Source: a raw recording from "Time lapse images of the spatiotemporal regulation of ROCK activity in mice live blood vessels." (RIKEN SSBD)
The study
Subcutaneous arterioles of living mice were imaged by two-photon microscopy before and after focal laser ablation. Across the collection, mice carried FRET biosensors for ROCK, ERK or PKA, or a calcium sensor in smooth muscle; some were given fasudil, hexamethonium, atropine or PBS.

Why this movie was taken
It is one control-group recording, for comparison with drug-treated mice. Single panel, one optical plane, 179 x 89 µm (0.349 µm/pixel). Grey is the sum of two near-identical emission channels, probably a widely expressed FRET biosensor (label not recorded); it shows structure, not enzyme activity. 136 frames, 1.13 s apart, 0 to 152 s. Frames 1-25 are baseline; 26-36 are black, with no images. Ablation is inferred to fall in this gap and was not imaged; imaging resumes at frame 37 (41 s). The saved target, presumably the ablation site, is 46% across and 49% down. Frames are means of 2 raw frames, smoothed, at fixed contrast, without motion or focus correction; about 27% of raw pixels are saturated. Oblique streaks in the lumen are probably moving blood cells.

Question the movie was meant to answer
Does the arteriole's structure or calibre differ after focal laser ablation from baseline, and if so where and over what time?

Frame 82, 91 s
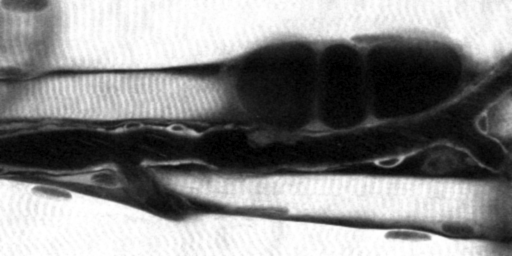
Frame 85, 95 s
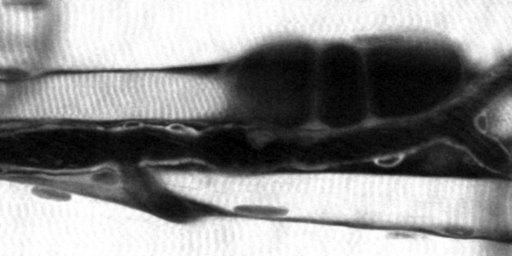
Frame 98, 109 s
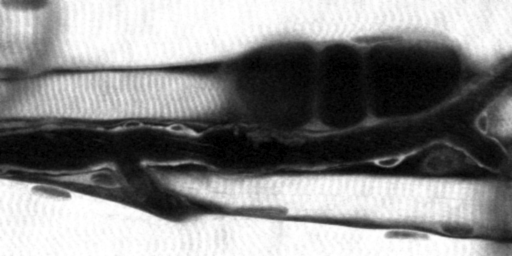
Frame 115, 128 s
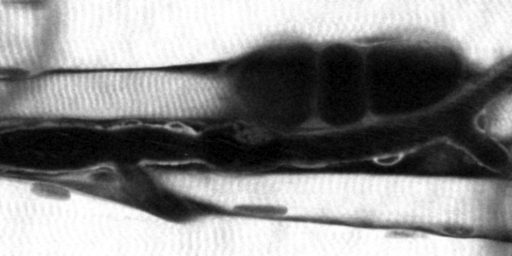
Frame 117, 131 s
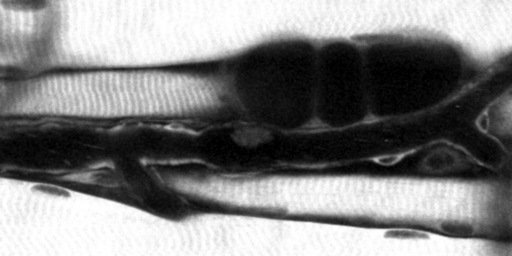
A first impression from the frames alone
Successive aggregates slide slowly along the wall before letting go, while the wound spot reloads. Frames: after the main mass is lost at 86-87 s, lobes creep toward the fork at about 1-2 µm/s (88-95, 100-109, 113-117 and 141-145 s). One then speeds up and leaves at 119-120 s, and fresh material collects near the same target spot. Knowledge: injury thrombi can have a firm core and a loose shell that embolizes. Inference: slow sliding far below blood speed suggests bonds continually breaking and reforming, or stretched tethers, with an adhesive site that is renewed rather than sealed. Platelet identity is inferred.

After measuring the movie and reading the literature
Clot pieces creep along injured vessel before disappearing
In one recording of a laser-wounded arteriole in a living mouse, two pieces of a probable blood clot crept along the vessel wall at about one to two micrometres per second, far slower than the blood, before disappearing, and new material then built up at the same wound.

Not tested, and not testable here: what the lumps are made of, and what holds them to the wall. The fixed-wall tracking control also crashed and was not rerun. What follows describes one vessel.

When a small spot on an arteriole wall is killed with a laser, blood meets a reactive wound. Here a granular mass, probably platelets, grew there within seconds to about 126 µm2, shrank slowly, and was lost abruptly between 85 and 87 s, leaving a lobe of about 12 µm2.

The reader reported that pieces slide slowly along the wall before letting go. Kymographs and tracking confirm slow sliding in three of the four stated windows. In the first, 88-95 s, the residual lobe was still, and a fainter trail that seemed to move by eye gave no net motion when tracked. The residual lobe then sped up to about 1 µm/s and disappeared near 109 s. A second lobe moved at 0.7 to 2 µm/s, leapt ahead, and was gone by 122 s. A third slid at 140-146 s but slowed and faded without a visible departure. Material gathered again at the wound from about 122 s, reaching 37.5 µm2 at 141 s. Blood streaks in three frames suggest 350-500 µm/s, given an inferred line time.

Tissue motion does not explain this: nearby fat cells stay within 0.4 pixel while lobes travel 20-80 pixels. Focus was steady during the two clear slides but less so later. Averaging two raw frames blurs the fastest steps but cannot make a slide over many frames. A single plane cannot fully separate leaving the wall from leaving the focus, and the second lobe's jump in area shows that some of it lay out of plane.

None of five other movies shows the full cycle. One, drug-treated, shows a plug creeping downstream at 0.5-1 µm/s, but slowing.

All three losses in this movie followed a speed-up, and one lobe's path fits an exponential. Yet its speed was level or falling at the end, the second lobe did not fit, and the third slowed. An accelerating release is therefore only a lead.

The best account is an unstable thrombus whose loose parts shear off while the wound keeps collecting material. The nearest paper opened, PMC10771506, already describes slow deformation and abrupt embolization after laser injury; a fluid-like outer clot and sliding adhesion are also known. What remains is the speed of two lobes in one vessel. The source paper was not found.

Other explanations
1. Stretching of one still-anchored, viscous thrombus rather than separate lobes sliding. About 40% as the detailed mechanism; compatible with the main account. For: lobe A stays joined to wound-side material by a thin band in frames 93-97, and the mass deforms before loss. Against: lobe B is a separate lump in this plane at frame 107.
2. Oblique material crossing the plane through focus shift. About 5% for lobes A and B, more for E. For: B's area jump, late correlation fall, A vanishing without a followed exit. Against: adipocytes and wall stay put while lobes move 20-80 px with conserved texture.
3. Leukocyte or red-cell aggregate, or ablation debris. About 12%. For: no platelet label; the sensor is in many cells. Against: it regrows at the wound over seconds, with texture finer than leukocytes.
4. Leukocyte rolling or crawling. About 2%. Lobes are irregular, merge with the mass and change size.
5. Averaging, display, saturation or splice artefact. About 1%. Lumen unsaturated, motion local and over many frames.

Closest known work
Nearest: PMC10771506 (opened, excerpts), laser-injured mouse cremaster arterioles. Same: clots grow and deform slowly, embolization is a discrete rapid change of volume, dense core and loose shell. Differs: no sliding speed of individual lobes along the wall in the excerpts read.

PMC13004377 (opened, excerpts). Same: non-occlusive thrombi grow, shrink and stabilize, and the weakly activated outer part was proposed to be fluid-like. Differs: modelling, and no repeated slide and reload in the excerpts.

PMC6763557 (opened, excerpts). Same: stop-and-go translocation, membrane tethers, "large rolling aggregates" on VWF, and emboli. Differs: rolling aggregates need extreme shear, which was not measured here.

PMC6899896 (not opened, abstract): increased embolization in Bambi-deficient mice in the laser model.

Left as new: speeds of two lobes before loss in one vessel. Only excerpts and ten searches stand behind this.

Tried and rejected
Tissue drift as the cause: rejected by registration. Focus shift: disfavoured for A and B, open for E. Uniform 1-2 µm/s sliding: rejected. Sliding at 88-95 s: tracked net speed 0.03 µm/s, not confirmed. Exponential fit for lobe B through its jump: failed, no better than a line. First streak-angle estimate: failed, replaced by a shear search usable in 3 frames. Fixed-wall null: crashed, not rerun.

